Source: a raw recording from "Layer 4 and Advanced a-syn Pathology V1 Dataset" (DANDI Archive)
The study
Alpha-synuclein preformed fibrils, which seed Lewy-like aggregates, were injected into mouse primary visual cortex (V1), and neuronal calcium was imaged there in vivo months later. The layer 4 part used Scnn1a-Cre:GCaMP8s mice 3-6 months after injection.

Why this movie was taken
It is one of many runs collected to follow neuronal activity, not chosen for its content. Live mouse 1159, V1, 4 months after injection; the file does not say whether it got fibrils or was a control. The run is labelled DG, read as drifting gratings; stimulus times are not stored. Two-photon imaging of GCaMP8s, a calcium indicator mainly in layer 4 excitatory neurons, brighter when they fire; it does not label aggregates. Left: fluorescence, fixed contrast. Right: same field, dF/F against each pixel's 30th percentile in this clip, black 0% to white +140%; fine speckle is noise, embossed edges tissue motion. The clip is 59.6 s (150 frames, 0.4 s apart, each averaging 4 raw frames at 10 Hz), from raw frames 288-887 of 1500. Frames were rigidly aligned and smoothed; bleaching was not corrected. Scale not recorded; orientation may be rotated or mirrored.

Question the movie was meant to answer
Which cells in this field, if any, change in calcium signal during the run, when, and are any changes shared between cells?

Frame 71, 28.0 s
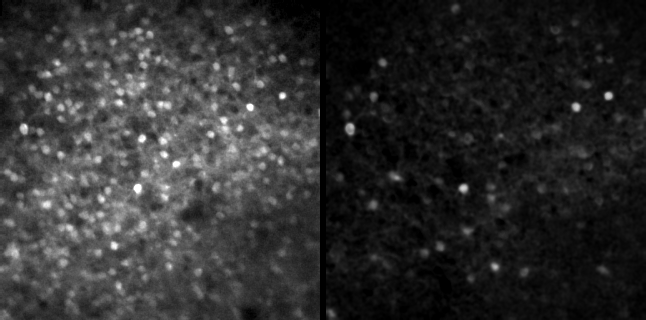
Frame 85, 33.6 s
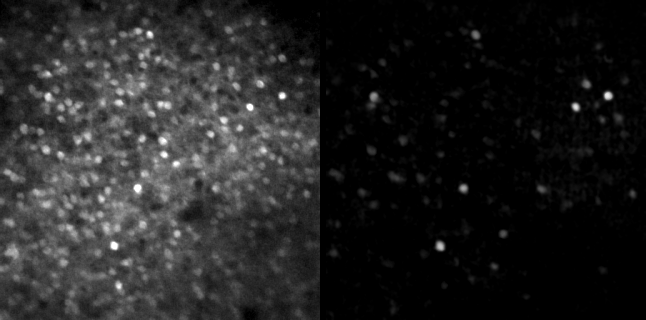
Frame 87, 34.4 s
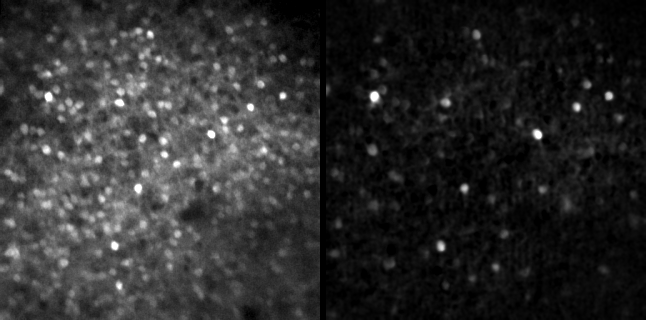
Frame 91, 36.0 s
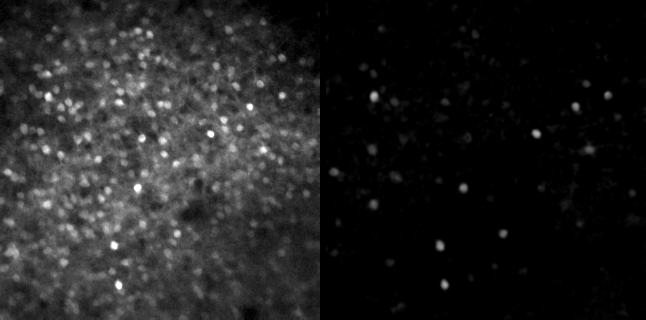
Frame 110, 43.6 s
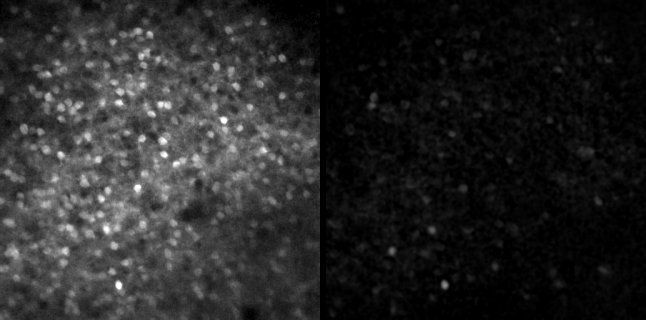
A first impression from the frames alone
The set active at about 25-32 s partly returns at 57.6-58.8 s with its strengths rearranged. Seen: cells active across 25.2-32.0 s reappear together at 57.6-58.8 s, including two of the trio, the lower-central neuron, the lone soma and the lower neuron. The lower neuron is weak in the first episode and near the ceiling in the second, while the trio's two members do the reverse. The notes treat the late rise as a new handover. Inference: membership may be preserved while each cell's gain changes, as with adaptation, a different but related stimulus, or a change of state.

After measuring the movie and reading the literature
Part of an active cell group returns once
In one recording from a mouse's visual cortex, part of a group of nerve cells active at about 25-36 seconds became active again once, at about 57 seconds, with different relative strengths; whether a repeated picture or the animal's own brain state caused this cannot be told.

The first reader noticed that cells active in mid-movie seem to come back at the end with changed strengths. The test that would settle the cause, alignment to stimulus times or to pupil and running, cannot be run: none are stored.

What is seen, in one event in one movie, is a partial return. All six cells the reader named as returning exceed their 38-56 s mean at about 57-59 s, the lone soma only weakly; a third marginal cell and a very bright neighbour stay silent. Of nine clear risers, five belonged to the early set, against 1.8 expected. Plain overlap of active sets was not significant (p=0.13). The change at 57 s nonetheless resembles the early pattern (r=0.50). Even allowing for the choice of best earlier window, 0 of 1000 surrogates and 0 of 59 other local steps in this movie matched as well. Focus change does not explain it.

Two details need correcting. The early episode lasts to about 36 s. The lower cell was not weak early: 92% against 119% late, while two early cells were clipped. Rank order, 0.93 within the early episode, falls to 0.18 late, but with seven cells the interval for that drop reaches zero, so the rearrangement is probable rather than shown.

Why the group returned is untested. Three of seven cells start at 25.2 and again at 57.2 s, and some grating runs carry a 4 s rhythm, which suggested an eight-step grating sequence. Without correction a 32 s recurrence looks strong here and in a sibling run. Corrected over candidate lags it is p=0.052 here and significant in 0 of 5 other movies, and the spontaneous run favours the same lag. This movie has no 4 s rhythm, several cells stay on for about ten seconds, and the late onset group overlaps one at 17.2 s more than that at 25.2 s, though a global brightening near 16.4 s weakens that comparison. I slightly favour an ongoing or state-driven group (about 45%) over a returning grating (about 40%).

Neither needs a special gain change. Recurring V1 groups keep most but not all members (PMC8376248), and repeated gratings in awake mice evoke responses that vary by shared gain plus cell-weighted offset (PMC4534383). What remains new is only this single instance in a layer 4 field. Nothing links it to alpha-synuclein, since treatment is unknown. The observation is real and ordinary; the clip ends during the late event, so the full run is the place to look next.

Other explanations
1. The same or opposite grating returned, about 40%. For: three cells start 32.0 s apart; 0.25 Hz power is raised in the same-mouse grating run (4.05x), mouse 1805 (3.28x) and mouse 1151 (2.18x), not in the spontaneous run (1.07x); 32 s is the best 4 s-multiple lag in this run and its sibling (uncorrected p=0.007 and 0.0145) and survives removing the late 4 s (p=0.003) or the seven cells (p=0.004). Against: corrected p is only 0.052 and 0.103; 3 other-mouse grating runs are not significant (0.967, 0.187, 0.945); in the spontaneous run 32 s is also the best such lag (corrected p=0.328). Decisive test, stimulus times, cannot be run.
2. Adaptation or cell-specific gain change as a distinct cause, about 7%. For: G and Y rise while B, C, D fall. Against: one event, n=7, clipped early values, interval for the rho drop touches 0, A and X do not return.
3. Focus or tissue motion, under 5%. Quiet-pixel texture: early-late 0.965, 50-56 s-late 0.969, so the plane did not revert; rises are in single somata. Some embossing is visible in frames 148-150.
4. Chance, under 5%: corrected null 0 of 1000.

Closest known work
Nearest, PMC8376248 (opened): layer 2/3 V1 ensembles by two-photon imaging in spontaneous and single-orientation grating sessions; stable ones keep most, not all, neurons. Same: partial membership on recurrence. Differs: layer 2/3, weeks, many repeats, no fibrils. Left as new: only that one such partial return is seen in a layer 4 field of this dataset.
PMC4534383 (opened): V1 single-trial grating responses, including awake mice, vary by shared gain plus an additive offset weighted per cell. Same: relative amplitudes change with the same drive. Differs: spikes, many trials.
PMC9481246 (opened): behavioural state changes similarity of repeated V1 responses, mixing independently with stimulus signals. Differs: natural movies, longer intervals.
PMC6971207 (opened): layer 4 calcium responses to a familiar phase-reversing grating adapt within session. Differs: stimulus, average responses.
PMC8643497 (opened): cortical dysfunction after striatal alpha-synuclein seeding; passages read mention hyperactivation, no recurring groups.
PMC8397766 (not opened, abstract only): grating responses highly stable across sessions.

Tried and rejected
A fixed 32 s stimulus cycle as the committed explanation: strong uncorrected, but corrected p=0.052 here, 0 of 5 other movies significant, and the spontaneous run also peaks there; kept only as a rival. Raw z-scored similarity: late event matches mainly the frames just before it, because slow drift and tonic late cells dominate. Active-set overlap: p=0.13. Folding onsets at 4 s: no clear locking here.
Processing artefacts. The right panel's 30th-percentile baseline and zero floor hide decreases, and its ceiling clips B and C; the left panel also clips bright cells, flattening B, C, D and X in the early episode, so early amplitude differences are compressed and ranks there are uncertain. Averaging 4 frames limits timing to 0.4 s but cannot create a return after 20 s of quiet. Excerpting matters: the clip ends during the late event, whose length and later recurrences are unknown. Rigid alignment leaves residual shifts up to 0.6 px. Light leak: dimmest pixels changed by 0.0 near 25 s and -2.1 near 57 s, but +18.6 at 16.4 s, so a leak or global change there is not excluded; this weakens the 17.2 s onset comparison.

